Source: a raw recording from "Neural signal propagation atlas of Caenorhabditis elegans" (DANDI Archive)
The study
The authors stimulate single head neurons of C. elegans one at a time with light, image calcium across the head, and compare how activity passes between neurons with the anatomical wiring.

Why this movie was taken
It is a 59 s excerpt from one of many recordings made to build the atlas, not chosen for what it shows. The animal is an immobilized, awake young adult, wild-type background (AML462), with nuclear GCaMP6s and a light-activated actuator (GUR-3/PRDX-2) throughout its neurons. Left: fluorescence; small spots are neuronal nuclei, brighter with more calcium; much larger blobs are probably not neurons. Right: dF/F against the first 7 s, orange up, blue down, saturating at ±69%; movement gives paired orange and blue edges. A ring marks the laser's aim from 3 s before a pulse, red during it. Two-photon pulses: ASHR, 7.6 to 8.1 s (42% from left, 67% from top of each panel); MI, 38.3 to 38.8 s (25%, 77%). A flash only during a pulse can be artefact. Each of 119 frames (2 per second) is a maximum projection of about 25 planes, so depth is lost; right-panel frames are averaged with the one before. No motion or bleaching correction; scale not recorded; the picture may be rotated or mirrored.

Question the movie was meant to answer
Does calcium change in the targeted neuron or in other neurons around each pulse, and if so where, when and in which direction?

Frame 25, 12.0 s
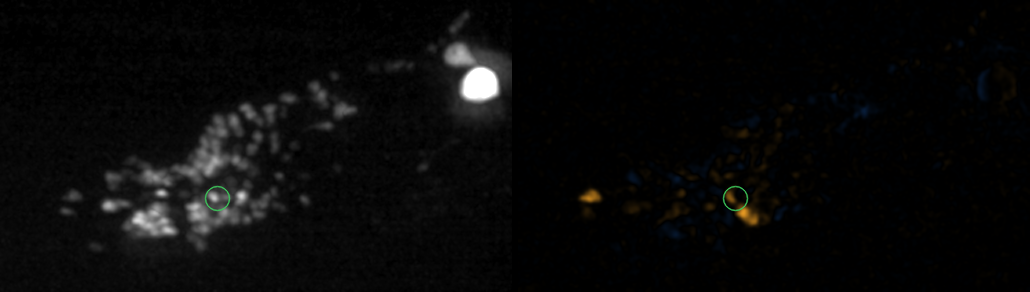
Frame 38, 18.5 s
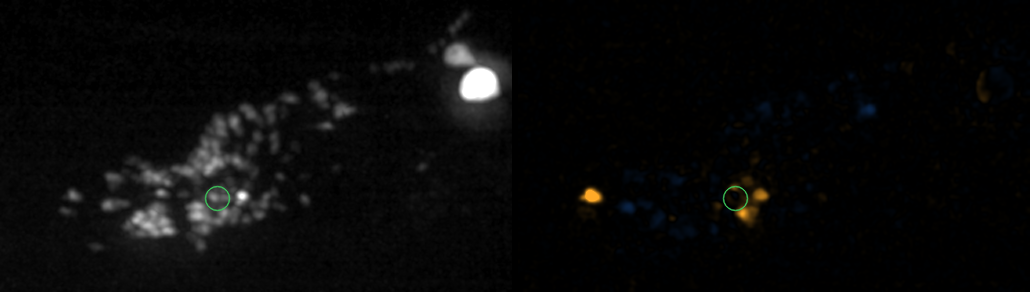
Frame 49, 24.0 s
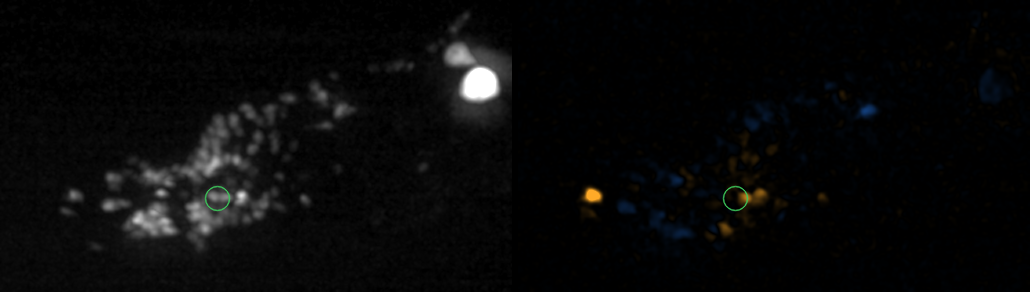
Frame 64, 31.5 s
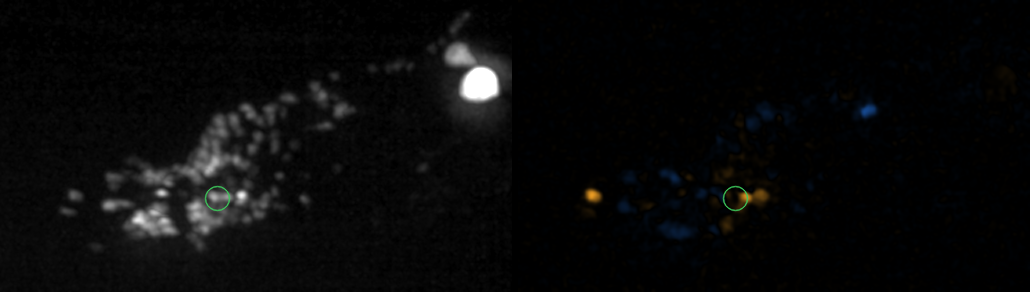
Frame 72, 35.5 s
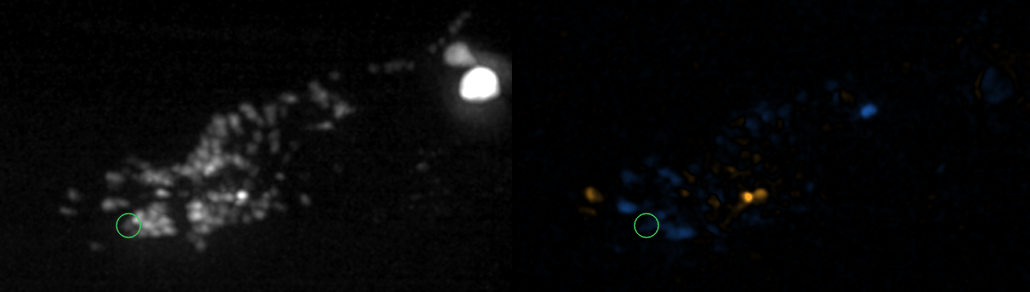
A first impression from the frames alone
A distant nose-end neuron gives a far larger and longer calcium rise than the targeted ASHR. Seen: this neuron starts rising by about 9 s, climbs smoothly to nearly four times its starting brightness near 20 s, loses half its peak rise by about 28.5 s and nears baseline after 50 s. ASHR stays only 20 to 40% raised and is back at rest by 16 to 18 s. The neuron therefore keeps gaining calcium after ASHR has recovered. Inference: a persistent inward current, recurrent input, a slow peptide signal or a spontaneous event could each hold this calcium up. Nuclear reporter lag alone is unlikely, because MI in the same animal peaks about 2 s after its light. The size mismatch may partly reflect dF/F being diluted in ASHR by overlapping nuclei.

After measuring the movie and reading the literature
Slow nose-end cell rise after nociceptor pulse
After one half-second light pulse on a pain-sensing neuron in a worm's head, one unidentified cell near the nose slowly brightened to about 3.5 times its starting level and took over 30 seconds to fade, longer than the targeted neuron, but this was seen once and neither cause nor mechanism is tested.

Untested first: there is one ASHR pulse, no mock-pulse recording, no cell name and no mutant, so cause and mechanism are open.

What is seen, in 1 of 71 nuclei in 1 movie: a cell near the nose was flat, began rising within about 1.5 s of the pulse, reached about 3.6 times baseline at 19 s, lost half its rise by 30.5 s and was near baseline after 50 s. Its position and size held while summed light rose almost fourfold, so focus or drift did not make it. ASHR rose 25-38% and was at rest by about 18 s. I place ASHR by the laser flash, but a second nucleus inside the ring rises and stays up to the end; if that were ASHR the contrast fails. In absolute counts the nose-end gain is only 1.6 times ASHR's.

Could processing make it? The left panel measured here is not time-averaged or dF/F-scaled, and the rise persists without my wobble correction. Projection cannot create a gain confined to one nucleus with fixed outline, but it could merge two cells at different depths, and overlap dilutes ASHR's dF/F. The excerpt limits the baseline to 7.5 s, which weakens any claim that the event was evoked.

Evoked? More likely than not, about 65%. Two of 71 nuclei show events above +100%, both starting at 9.5-10 s, none in the next 25 s; off-pulse rates predict 0.2-0.4. Against this, the number of nuclei rising at the pulse (4 of 71) is ordinary: 20 of 58 fake times show as many. Among the other movies, comparable non-target events follow the first pulse in 2 of 5, not the 4 of 5 I first counted, because two were the targets themselves. Some targets have half-widths of 25-34 s, so slowness is not special.

"Keeps gaining after ASHR has recovered" is barely true: most of the rise is done by 15.5 s, while ASHR is still falling. Filtering ASHR through 15.5 s and 2 s exponentials fits to R2 0.969, the source paper's own kind of kernel. A free-onset curve gives 0.958 and shifts of 2 s matter little, so the fit shows sufficiency, not cause. MI decays five times faster in the same animal, against reporter lag alone.

The nearest paper is the source, PMC10632145, whose matrix probably holds the pair; then sustained AIB calcium (PMC6193023) and FLP-to-OLQ excitation (PMC3145979). What is left as new is one unnamed slow response, seen once.

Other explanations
1. Spontaneous event coinciding with the pulse, about 25-30%. For: one trial, 7.5 s baseline, off-pulse events occur, responder number ordinary at the pulse. Against: timing, and a second large event starting at about the same time.
2. Pulse-triggered network-state change (worm 45: 15 non-target nuclei over +100% after one pulse, before the second). For: some cells here rise later and stay up. Against: few cells. Overlaps with the evoked reading.
3. Active persistence (inward current, store release, recurrent input) or slow peptide as a necessary ingredient, about 15-20%. For: tau five times MI's in the same animal. Against: passive filtering fits; slow targets exist. No mutant, drug or identity test.
4. ASHR mis-assigned to (213,197) rather than (227,197), about 5%. For: both lie in the ring, and (227,197) outlasts the nose-end cell. Against: flash at 213.
5. Direct off-target light: about 3% for the nose-end cell; likelier for (224,212), about 16 px from the ring centre.
6. Focus, drift or bleed-through: below 2%.
7. Reporter lag alone: MI's faster course argues against it, but nuclear calcium handling differs between cells.

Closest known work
Nearest: PMC10632145 (opened), same experiment and kernel description; this is one instance. Left as new: only the single-trial amplitude and duration mismatch for an unnamed cell, which may already sit in its data.
PMC6193023 (opened): high quinine, detected mainly by ASH, gives large sustained calcium in interneuron AIB through GLR-5 and IP3 stores. Same: slow downstream calcium after ASH-mediated input. Differs: prolonged chemical stimulus, identified interneuron.
PMC3145979 (opened): the nociceptor FLP excites nose sensory neuron OLQ through the RIH gap-junction hub. Differs: FLP, touch, identified cells, no outlasting claim.
PMC11941935 (opened): gap-junction network modulating ASH behaviour; no calcium measurement of this kind.
PMC11228852 (opened, TWISP): GUR-3-evoked transients resemble odour-evoked ones in rise and fall.
PMC9521893 (abstract only): native peroxide sensing through GUR-3 and LITE-1; a lead only.

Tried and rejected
Focus, drift: rejected. One-exponential ASHR filter (R2 0.930, early misfit -0.32), impulse through two exponentials (0.907) and (224,212) as driver (0.859) fit worse than two exponentials on ASHR (0.969). Shifted-ASHR test did not discriminate. Fake-pulse test: responder number not unusual. MI pulse: nose-end cell 0.82 before, 0.75 at 40-44 s against 0.58 expected from decay; too small to claim, and it shows the decay is not a clean exponential. Correlation of companion with main cell 0.54. Event counts: a check included saturated-blob peaks; a check removed these but still counted targets; a check separates targets and replaces both. A check failed and was rerun. Cell identity not settled.

